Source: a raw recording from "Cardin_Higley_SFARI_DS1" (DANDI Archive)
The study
MeCP2 regulates gene expression; its loss causes Rett syndrome and its excess causes MECP2 duplication syndrome. Widefield calcium imaging was used to compare large-scale neocortical activity in awake, head-fixed control, MeCP2 knock-down and MeCP2 overexpression mice.

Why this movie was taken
It is one recording of many, not chosen for what it shows. It shows male mouse 02, MeCP2 overexpression group (CRISPR), with no stimulus listed. Both hemispheres of the dorsal neocortex are seen from above. GCaMP (470 nm excitation) brightens with pooled neural activity; each pixel pools many cells. The authors corrected for blood-flow effects. Left: fluorescence, fixed contrast. Right: change from each pixel's mean in this clip, -3.2% (black) to +3.6% (white), smoothed, with dim and noisy pixels damped. Changes along the midline and rear veins are likely residual blood signal; mottling is noise. The clip covers 0 to 59.7 s in 200 frames, each averaging 3 raw frames (10 Hz, so about 0.3 s), with every 4th image line used and enlarged by interpolation. Motion and bleaching were not corrected in making the clip. Wheel speed stays near 0 cm/s; face movement, in 2 s means, is mostly 40 to 69 on a 0 to 100 session scale. Spatial scale is not recorded; the view may be rotated or mirrored.

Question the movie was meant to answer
How does activity across the dorsal neocortex vary over time and between areas in an awake MeCP2 overexpression mouse without a listed stimulus?

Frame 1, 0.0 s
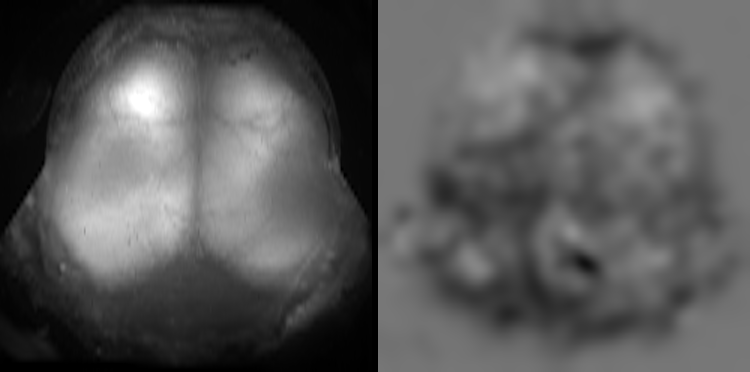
The dorsal neocortex of an awake mouse lies under the camera, its two hemispheres split by the midline and parting at the rear, where the darker tissue is probably midbrain or cerebellum. That makes the narrow end frontal/motor cortex, the middle mostly somatosensory, and the back visual and retrosplenial. Spiking and synaptic input let calcium into neurons, where it binds GCaMP, so each pixel reports the pooled activity of many cell bodies and processes. In other awake mice, long-range corticocortical, callosal and thalamic connections, with arousal-linked neuromodulators, make these areas rise and fall together even without a stimulus. Excess MeCP2 could alter that coordination by changing gene expression, but one animal without a control cannot show it.

Right now activity is modest and uneven. Frontal cortex in both hemispheres sits slightly above its clip average, while central cortex, more clearly in one hemisphere, sits slightly below, perhaps part of a bilateral frontal fluctuation. The brightest frontal patch in raw fluorescence need not be the most active, since indicator expression and optics also set baseline brightness. The sharp dark spot beside a bright rim near the rear midline follows the large veins, so it is more likely residual blood signal than neuronal silence.

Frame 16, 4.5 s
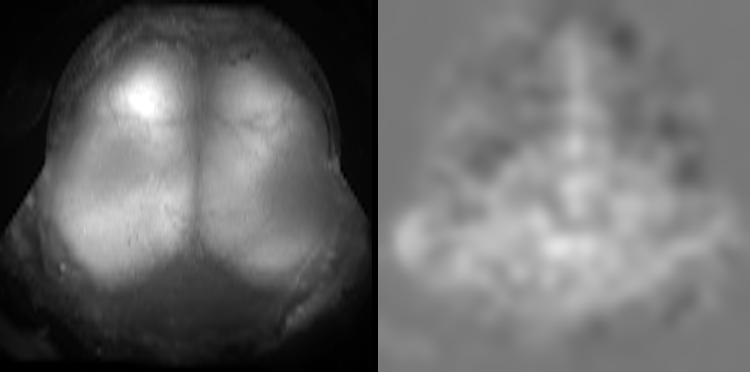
The cortex moves from a shared low through two brief, widespread rises, and then the balance shifts toward the back. By 1.5 s central and posterior cortex of both hemispheres has sunk to about 1% below its clip average, with frontal cortex least affected. At 2.1 s nearly the whole dorsal cortex stands about 1% above average, yet by 2.7 s central and posterior areas are below it again; a weaker rise follows at 3.3 s. Swings this broad and bilateral fit many neurons being pushed together by thalamic, callosal and neuromodulatory input. In other awake mice, ongoing fluctuations are likewise largely bilateral (PMC6510533), though the driver is not visible here. The wheel stays nearly still, so running is an unlikely cause; a small face movement or arousal shift remains possible.

By 4.5 s posterior cortex, probably visual and retrosplenial, sits above average on both sides while lateral frontal areas drop slightly below, reversing the opening front-to-back pattern. Some of this may be neuronal, but the strongest signal follows the midline and rear veins and spills onto tissue behind the cortex, so residual blood signal probably contributes. Sideways brain movement is unlikely, because the fluorescence image does not measurably shift.

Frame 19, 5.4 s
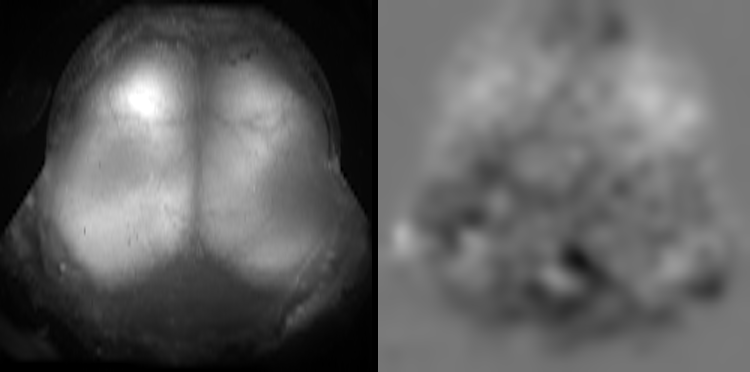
Activity swings back toward the front: frontal cortex gains calcium signal on both sides while central and posterior cortex lose it. The posterior excess halves by 4.8 s and is small by 5.1 s, when frontal areas of both hemispheres are more than 1% above average; by 5.4 s the rise is concentrated in two lateral frontal patches, stronger in one hemisphere, with most tissue behind them below average. Paired patches away from the midline fit neuronal activity in matching motor or anterior somatosensory areas, probably coordinated through callosal and shared thalamic input. A facial movement could recruit such areas, but its timing here is unknown.

The posterior drop probably reflects less synaptic drive and clearance of calcium from neurons. It is spread over about 0.9 s, roughly halving with each 0.3 s frame at first, which is brisk but possible for faster GCaMP variants, so its speed alone does not prove that the 4.5 s peak was vascular. The dark-bright pair returning at the rear midline veins is more likely blood signal than neurons.

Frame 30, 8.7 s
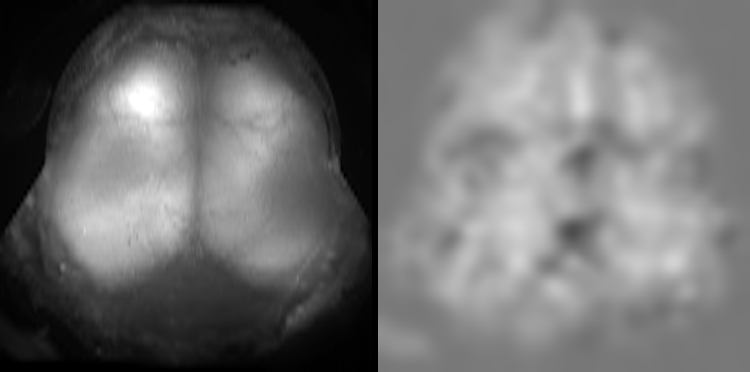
Frontal cortex holds its paired rise for nearly three seconds, weakening and recovering, before almost the whole dorsal cortex becomes more active together. Until 8.1 s both lateral frontal areas mostly stay above average while central cortex stays mostly at or below it; this persistence strengthens the case for sustained, bilaterally coordinated neuronal activity there. Meanwhile the midline and the arch of rear veins darken, most completely at 7.8 s, when central cortex also dips about 1.2% below average. This vessel-shaped change is probably residual blood signal, perhaps with changing flow or breathing; because an imperfect correction can err either way, it does not show whether blood volume rose or fell.

By 8.7 s, frontal, medial and posterior cortex in both hemispheres lie above average, while a lateral central patch on each side, probably somatosensory, lags. A rise this broad within 0.6 s fits shared thalamic or arousal-linked drive reaching many areas. However, the frontal midline flips from dark to bright and tissue behind the cortex brightens too, so blood signal may add to it.

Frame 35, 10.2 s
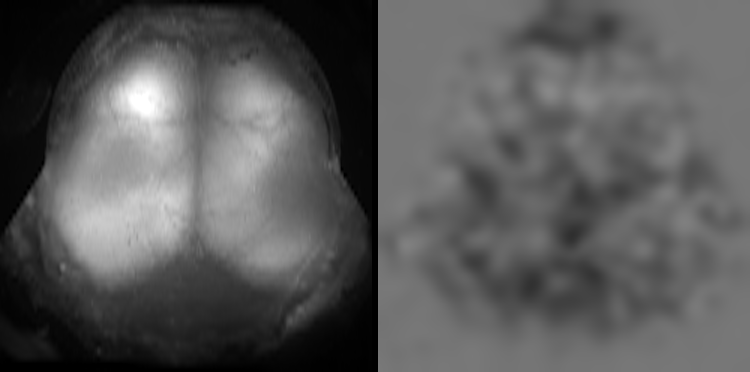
The cortex-wide rise peaks at about 9.0 s, then collapses into a shared low within roughly a second. At the peak, central and posterior cortex of both hemispheres, probably somatosensory and visual, reach about 2.4% above average and outdo lateral frontal cortex, and the lagging somatosensory patches have mostly caught up. Signal then falls stepwise: about 1.4% above average in central and posterior cortex at 9.3 s, about 0.6% at 9.6 s with frontal areas highest, and below average across most cortex by 10.2 s, with central and posterior areas lowest.

The gradual, bilateral fall fits many neurons losing common excitatory drive while calcium is pumped out and unbinds from GCaMP. Posterior cortex swings further than frontal cortex, which stays closer to average, perhaps because its sustained input persists. Withdrawal of thalamic or arousal-linked drive is a plausible cause, but neither is seen. The frontal midline flares at 9.0 s, flickers and is near average by 9.9 s, so blood signal may exaggerate the peak.

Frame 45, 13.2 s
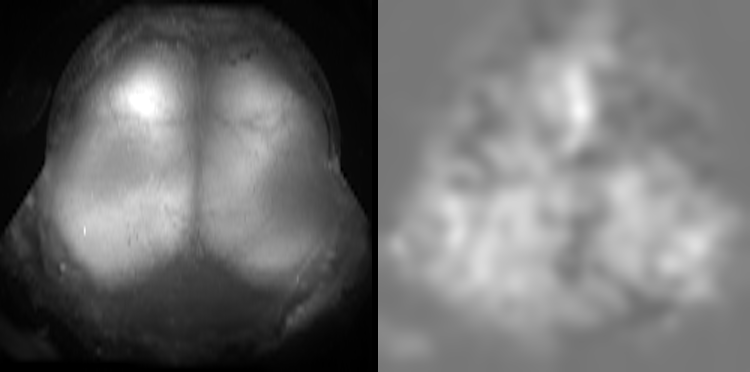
Activity again builds first in frontal cortex and then shifts to the back. As the shared low lifts, frontal areas of both hemispheres rise about 1% above average by 11.1 s and stay there through 11.7 s, while central and posterior cortex lingers near average. The frontal rise then fades. Weak posterior-lateral patches appear by 12.3 s, and by 13.2 s broad posterior cortex, probably visual and neighbouring association areas, is about 2% above average on both sides while lateral frontal cortex is near or below it. The paired posterior rise lies largely away from the rear midline, which stays comparatively dim, so a neuronal contribution is more convincing here than at 4.5 s.

The midline darkens sharply at 12.6 s, then its frontal part turns bright by 13.2 s, much as before the 9.0 s peak; this is probably blood signal. Posterior highs near 4.5, 9.0 and 13.2 s are roughly evenly spaced, but a rise at 2.1 s, about as strong as that at 4.5 s, breaks the spacing, so they do not establish a rhythm.

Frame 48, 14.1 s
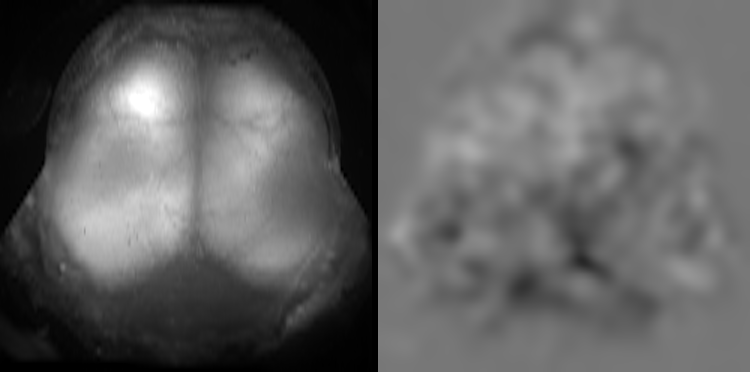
Posterior cortex loses its shared high, and the balance tips back toward the front. Most of the loss comes first and fast: by 13.5 s posterior areas of both hemispheres have lost more than half of their excess, then they drift down through 13.8 s to mostly below average by 14.1 s, though a few lateral posterior spots stay higher. Frontal cortex changes less, with its lateral parts recovering to slightly above average. The slower decline fits posterior neurons losing common excitatory drive while calcium clears and leaves GCaMP; frontal neurons probably keep some input of their own.

The initial drop within one frame coincides with the frontal midline losing its bright streak, which weakens my earlier case that the 13.2 s posterior peak was largely neuronal; blood signal may have inflated it. The rear midline and venous arch darken by 13.5 s and again more sharply by 14.1 s, so the deepest low there is probably vascular. As after the 4.5 and 9.0 s peaks, a posterior high gives way to relative frontal dominance.

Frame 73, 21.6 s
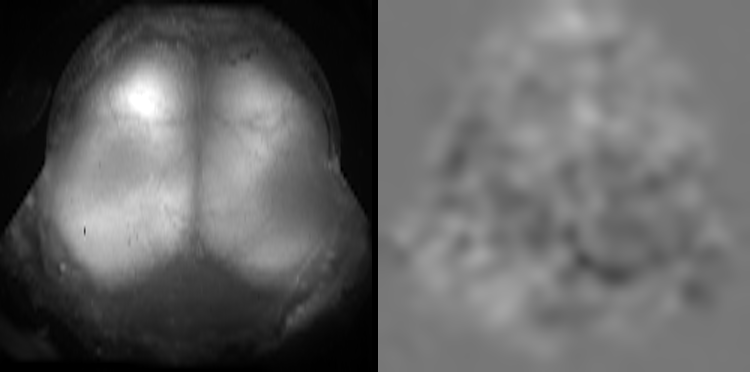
The cortex passes through a shared low, has one more broad rise, and then settles into weak, patchy activity. Central and posterior areas are about 0.5% below average at 14.4 to 15.0 s, then rise within a frame at 15.6 s, reaching about 1 to 1.6% on both sides through 15.9 s while frontal cortex gains less. After a dip at 16.2 s a weaker rise follows at 16.5 s, with frontal cortex joining. Shared thalamic or arousal-linked drive could recruit both hemispheres. A lateral strip, probably somatosensory cortex, stays near 1.5% from 15.6 to 16.5 s in one hemisphere with a weaker partner, so local whisker or facial input may add to the shared drive. The frontal midline and tissue behind the cortex brighten too, so blood signal may inflate the rise.

By 18.0 s the whole midline and neighbouring medial cortex are low while lateral cortex stays near average, a pattern better explained by blood signal along the sagittal sinus than by neuronal silence. Frontal cortex of one hemisphere remains lower at 19.2 s, but by 21.6 s only a faint frontal excess over central cortex remains, suggesting weaker common drive. The 15.6 s rise comes only 2.4 s after the 13.2 s peak, so the highs are not evenly spaced.

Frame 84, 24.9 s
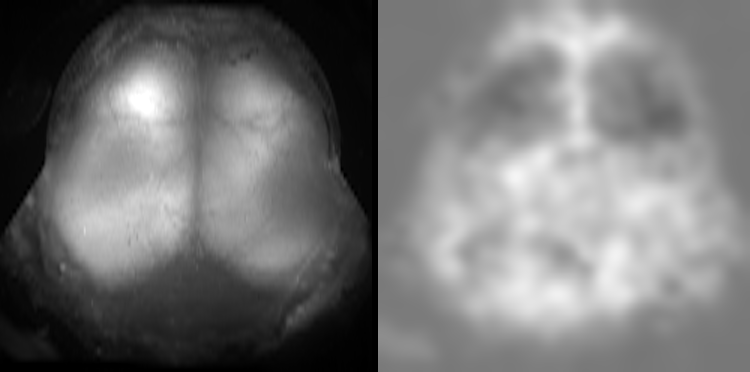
Frontal and more posterior cortex separate into opposite states, the clearest split so far. A rise at 21.9 to 22.2 s lifts posterior cortex about 1 to 1.6% on both sides, more in one hemisphere, and ends within a frame in a shared low at 22.8 to 23.1 s. A second rise at 23.7 s at first includes frontal cortex. Central cortex then climbs step by step, from about 1% to 2.4% by 24.9 s, while frontal cortex slips, so that a matching frontal patch in each hemisphere, probably motor cortex, is near or below average from 24.6 s. Shared thalamic or callosal drive could be recruiting probable somatosensory, visual and retrosplenial areas while frontal neurons lose excitation or are inhibited; neither is seen directly.

Vascular signal surrounds this change: the rear veins darken at 22.8 s, the frontal midline brightens at 23.7 s, and a compact flare, too focal for a cortical area, appears near the venous confluence at 24.3 s. Blood signal therefore may inflate the rise and probably brightens the midline and frontal rim, though the paired frontal lows on either side of the midline fit neurons better.

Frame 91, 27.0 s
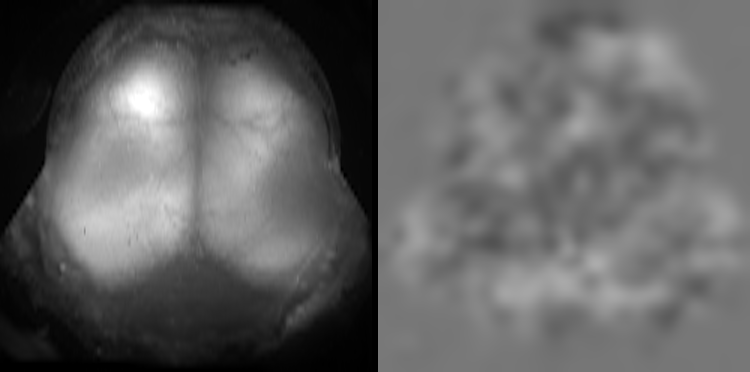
Frontal cortex joins the rise, so the front-back split gives way to about a second of widespread elevation before the whole dorsal cortex settles. The paired frontal lows largely lift by 25.2 s, and most areas of both hemispheres stay 1 to 2% above average through 25.8 s, with frontal cortex still weaker than central and posterior cortex. Common thalamic or arousal-linked drive could sustain this. The signal then drains away over about a second: by 26.4 s posterior and frontal areas are only slightly raised while central cortex is still about 1% above average, and by 27.0 s central and much of frontal cortex are slightly below it, as expected if neurons lose that drive and calcium clears.

Because the frontal lows reverse within one 0.3 s frame, while the frontal midline flares strongly, my earlier suggestion that they reflected frontal inhibition now looks weaker. The midline flare dips and returns by 25.8 s, and the rear excess crosses the midline onto tissue behind the cortex, so blood signal probably inflates the plateau. The patchy signal left at 27.0 s shows no clear regional pattern.

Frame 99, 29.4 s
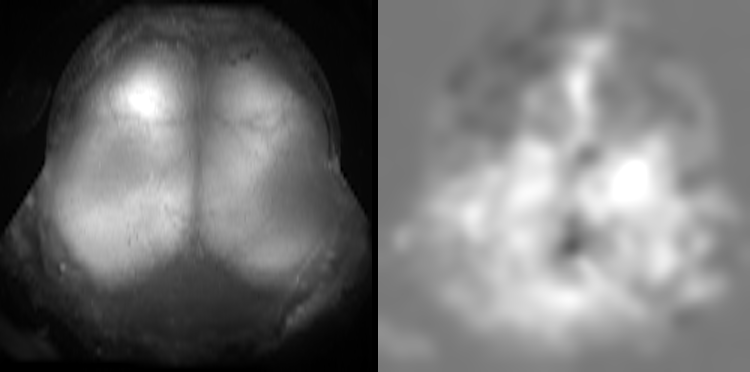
After about two seconds of weak activity, central and posterior cortex of both hemispheres become strongly active while frontal cortex largely stays out. From 27.3 to 28.5 s most areas hover near or below average, with only a faint lateral rise in one hemisphere by 28.2 s; at 28.8 s most of the cortex dips together, about 0.6% below average, while the frontal midline and a side vein darken, so blood signal probably contributes. Mild elevation appears on both sides at 29.1 s and surges to about 2.3 to 3.3% by 29.4 s, strongest in a medial central patch, probably limb or trunk somatosensory cortex, with a weaker partner across the midline. Shared thalamic and callosal drive could recruit both sides, and a jump within one 0.3 s frame is plausible because GCaMP usually brightens faster than it dims.

Lateral frontal cortex stays near average or only slightly above it, a weaker form of the 24.9 s split, so that pattern is not a one-off, though inhibition remains unproven. The frontal midline flares and tissue behind the cortex brightens, so blood signal may add to the surge, but the uneven paired patches beside a still-dark rear midline suggest a neuronal component.

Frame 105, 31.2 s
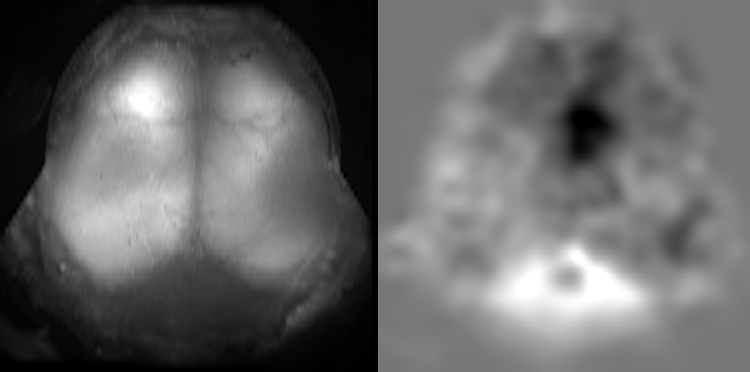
The central and posterior surge peaks at 29.7 s, then fades from back to front over about a second, leaving little clear regional activity in the cortex. At the peak, matching medial patches, probably limb or trunk somatosensory cortex, are at least 3.5% above average in both hemispheres, which reaches the top of the display, so any remaining difference between them cannot be read. As expected if shared thalamic or callosal drive recruits both sides, they rise and fall together, while lateral frontal cortex stays much weaker. Posterior cortex is near average by 30.3 s, but central cortex still holds about 2% at 30.0 s and more than 1% at 30.3 s, stronger on the side that was stronger at 29.4 s, before nearing average by 30.6 s. That slower central decline fits lost drive and calcium clearance, with somatosensory areas perhaps keeping some input longer. The frontal midline flare fades too, so blood signal may have inflated the peak, and the rear midline also brightened at 29.7 s, weakening my earlier use of its darkness as evidence for neurons.

From 30.6 s, the rear venous arch and tissue behind the cortex stay very bright, while the frontal midline darkens deeply by 31.2 s. These opposite changes along the venous drainage probably reflect shifting blood volume, not visual activation and frontal silencing.

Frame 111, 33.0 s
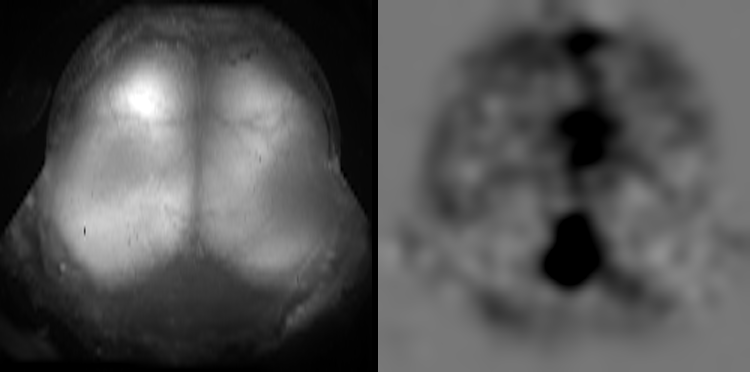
The large veins change far more than the cortex here. The sagittal sinus brightens along its whole length at 31.5 s, peaks at 31.8 s together with one rear branch, fades by 32.1 s, and is deeply dark at several midline spots and the venous confluence by 33.0 s. That vessel-shaped swing probably reflects shifting blood volume or oxygenation.

The cortex follows more weakly: at 31.8 s most areas of both hemispheres rise briefly, by about 0.3 to 1.4%, and are mostly back near or below average by 32.1 s, a change that could mix shared neuronal drive with blood signal. Frontal cortex slips below average by 32.1 s and stays mostly low, while posterior cortex is near or slightly above average through 32.7 s. By 33.0 s frontal and central areas are about 1% below average on both sides and posterior areas only slightly low, so a broader low is beginning. Neurons may be losing shared excitatory drive, but the sinus darkens in the same frame. The 31.8 s flare matches or exceeds the earlier flares without a strong cortical surge, so a midline flare alone does not show that earlier surges, such as at 29.7 s, were largely vascular.

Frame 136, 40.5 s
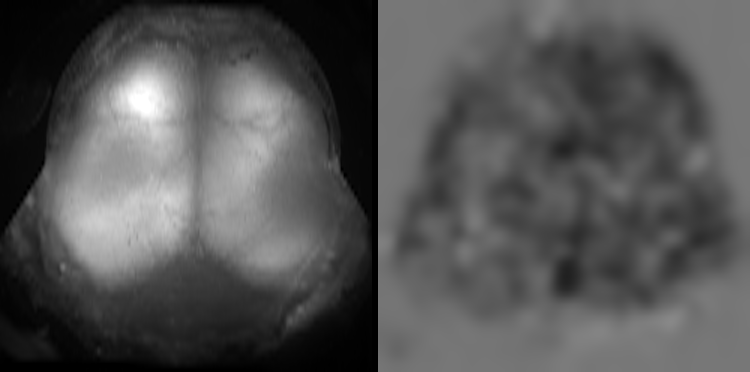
The whole dorsal cortex sinks into its deepest low so far, then recovers only part of the way. From 33.3 s all areas of both hemispheres fall together, reaching about 1.5 to 2.4% below average at 33.6 to 33.9 s and remaining about 1% low through 35.1 s. Neurons may lose common drive, but the sinus, the venous confluence, the frontal rim and tissue behind the cortex darken as much or more, so a change in blood volume or oxygenation probably contributes heavily. In mice expressing an activity-independent fluorescent protein, such occlusion changes the signal as much as calcium sensors do (PMC12119086). Face movement is near the top of its range from 32 to 38 s, so an arousal-linked vascular response is possible.

Recovery is uneven. By 35.7 s lateral central patches on both sides, probably somatosensory, are slightly above average and frontal cortex is near it, while posterior cortex is still about 1% low. Frontal cortex sinks again at 37.2 to 37.5 s, lateral and frontal cortex of one hemisphere is mildly active at 38.4 s, where local whisker or facial input is possible, and the midline and confluence darken at 39.0 s. By 40.5 s both hemispheres share a broad low of about 1%, with no strong rise since 33 s.

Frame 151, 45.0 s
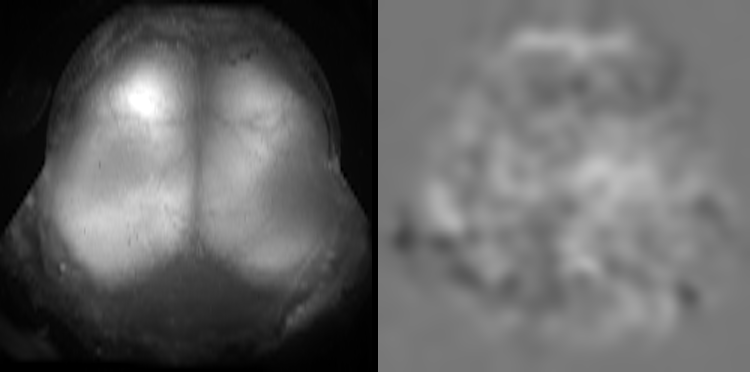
The cortex stays in its low-activity state, but the front-back seesaw continues in weak form. The shared low at 40.5 s lifts to about average by 41.4 s, then returns by 42.0 s mainly in central and posterior cortex of both hemispheres, while much of frontal cortex stays near average through 42.6 s. By 43.5 s posterior and medial areas have recovered and frontal cortex is slightly lower. Posterior neurons probably lose and regain common excitatory drive while frontal neurons follow partly separate input. The darkest band at 42.0 s follows the rear venous arch, so blood signal probably deepens that low.

By 45.0 s medial central cortex, probably limb or trunk somatosensory, rises mildly, more in one hemisphere, with frontal cortex somewhat below it. This resembles the 29.4 s surge but is much weaker, suggesting fewer neurons recruited or less synchrony. The focal flare at the venous confluence at 44.4 s and the bright strip across the frontal edge at 45.0 s are more likely vascular or movement-related.

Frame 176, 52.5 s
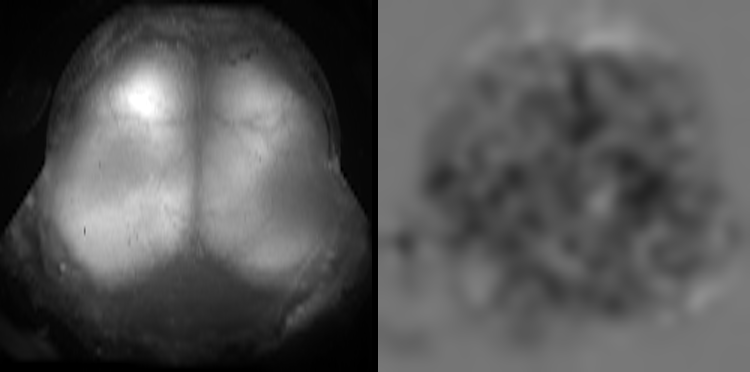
The cortex leaves its quiet stretch and swings through larger shared states, ending in one of its broadest lows. The rise seen at 45.0 s becomes bilateral at 45.3 s, with central and posterior cortex about 1% above average and frontal cortex near it, and is gone by 45.9 s. Mild lows follow, easing around 47.4 to 48.0 s and deepening by 48.6 s. At 50.1 s the front-back split returns: paired frontal areas, probably motor cortex, are below average while a lateral central patch, probably somatosensory, is slightly active in one hemisphere. One frame later central and posterior cortex of both hemispheres is about 0.8% above average, so shared thalamic or callosal drive explains this better than one-sided whisker input. By 51.3 s frontal cortex reverses to more than 1% above average and leads, then nearly all cortex falls about 1% below average by 52.5 s, with dark lateral central patches on both sides.

Those paired patches, away from the midline, fit many neurons losing common thalamic or arousal-linked drive, though blood signal could contribute. The confluence flares, intense at 45.3 s and again from 49.5 to 50.4 s, and the dark frontal midline at 52.5 s are more likely vascular, and the bright frontal rim suggests that blood signal inflated the 51.3 s rise.

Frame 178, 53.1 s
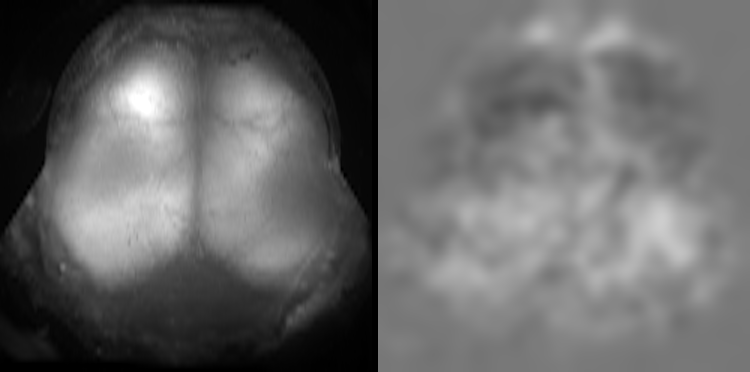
Posterior cortex escapes the shared low within about 0.6 s while frontal cortex stays in it, so the front-back split returns. Lateral posterior areas on both sides lift first, to about average or slightly above by 52.8 s, while the frontal and medial cortex is still low. By 53.1 s central and posterior cortex, probably somatosensory, visual and neighbouring association areas, is above average in both hemispheres, strongest in a lateral posterior patch on one side. Shared thalamic or callosal drive could be recruiting these neurons again.

Paired frontal areas, probably motor cortex, remain below average. Because they were already low at 52.5 s, this split needs only that frontal neurons miss the new drive; active inhibition need not be invoked.

The lateral start of the rise favours neurons over the large midline vessels. However, the frontal midline flips from dark to mildly bright by 53.1 s and tissue behind the cortex brightens slightly, so blood signal may add some.

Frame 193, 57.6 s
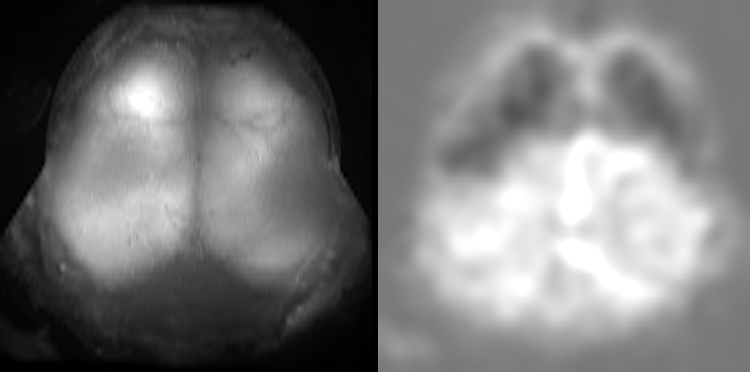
Central and posterior cortex reach a shared high of about 3%, rivalling the 29.7 s surge, while frontal cortex stays out of it. The 53.1 s rise fades by 54.0 s, and posterior areas of both hemispheres fall below average by 54.6 s. A mild central rise at 55.5 s, just under 1%, does not hold. Paired lateral frontal areas, probably motor cortex, are low from 54.9 s and deepest, about 1.5% below average, at 56.7 s, when the rest of the cortex is also low. Probable somatosensory, visual and retrosplenial areas then climb from 57.0 s to above 2% in most parts by 57.3 s and peak at 57.6 s on both sides, ending at a sharp front border. Shared thalamic or callosal drive could recruit them. Because the frontal low comes first and grows shallower as the surge builds, frontal neurons probably lost drive separately rather than being suppressed by the surge. Face movement is at its lowest from 56 to 58 s, so a burst of facial movement is an unlikely trigger.

The venous confluence swings from dark at 54.6 s to intensely bright from 55.2 to 56.1 s with at most that mild cortical rise, so the flare is probably vascular. At 57.6 s the midline and a rear vein are also brightest, so blood signal may inflate the peak.

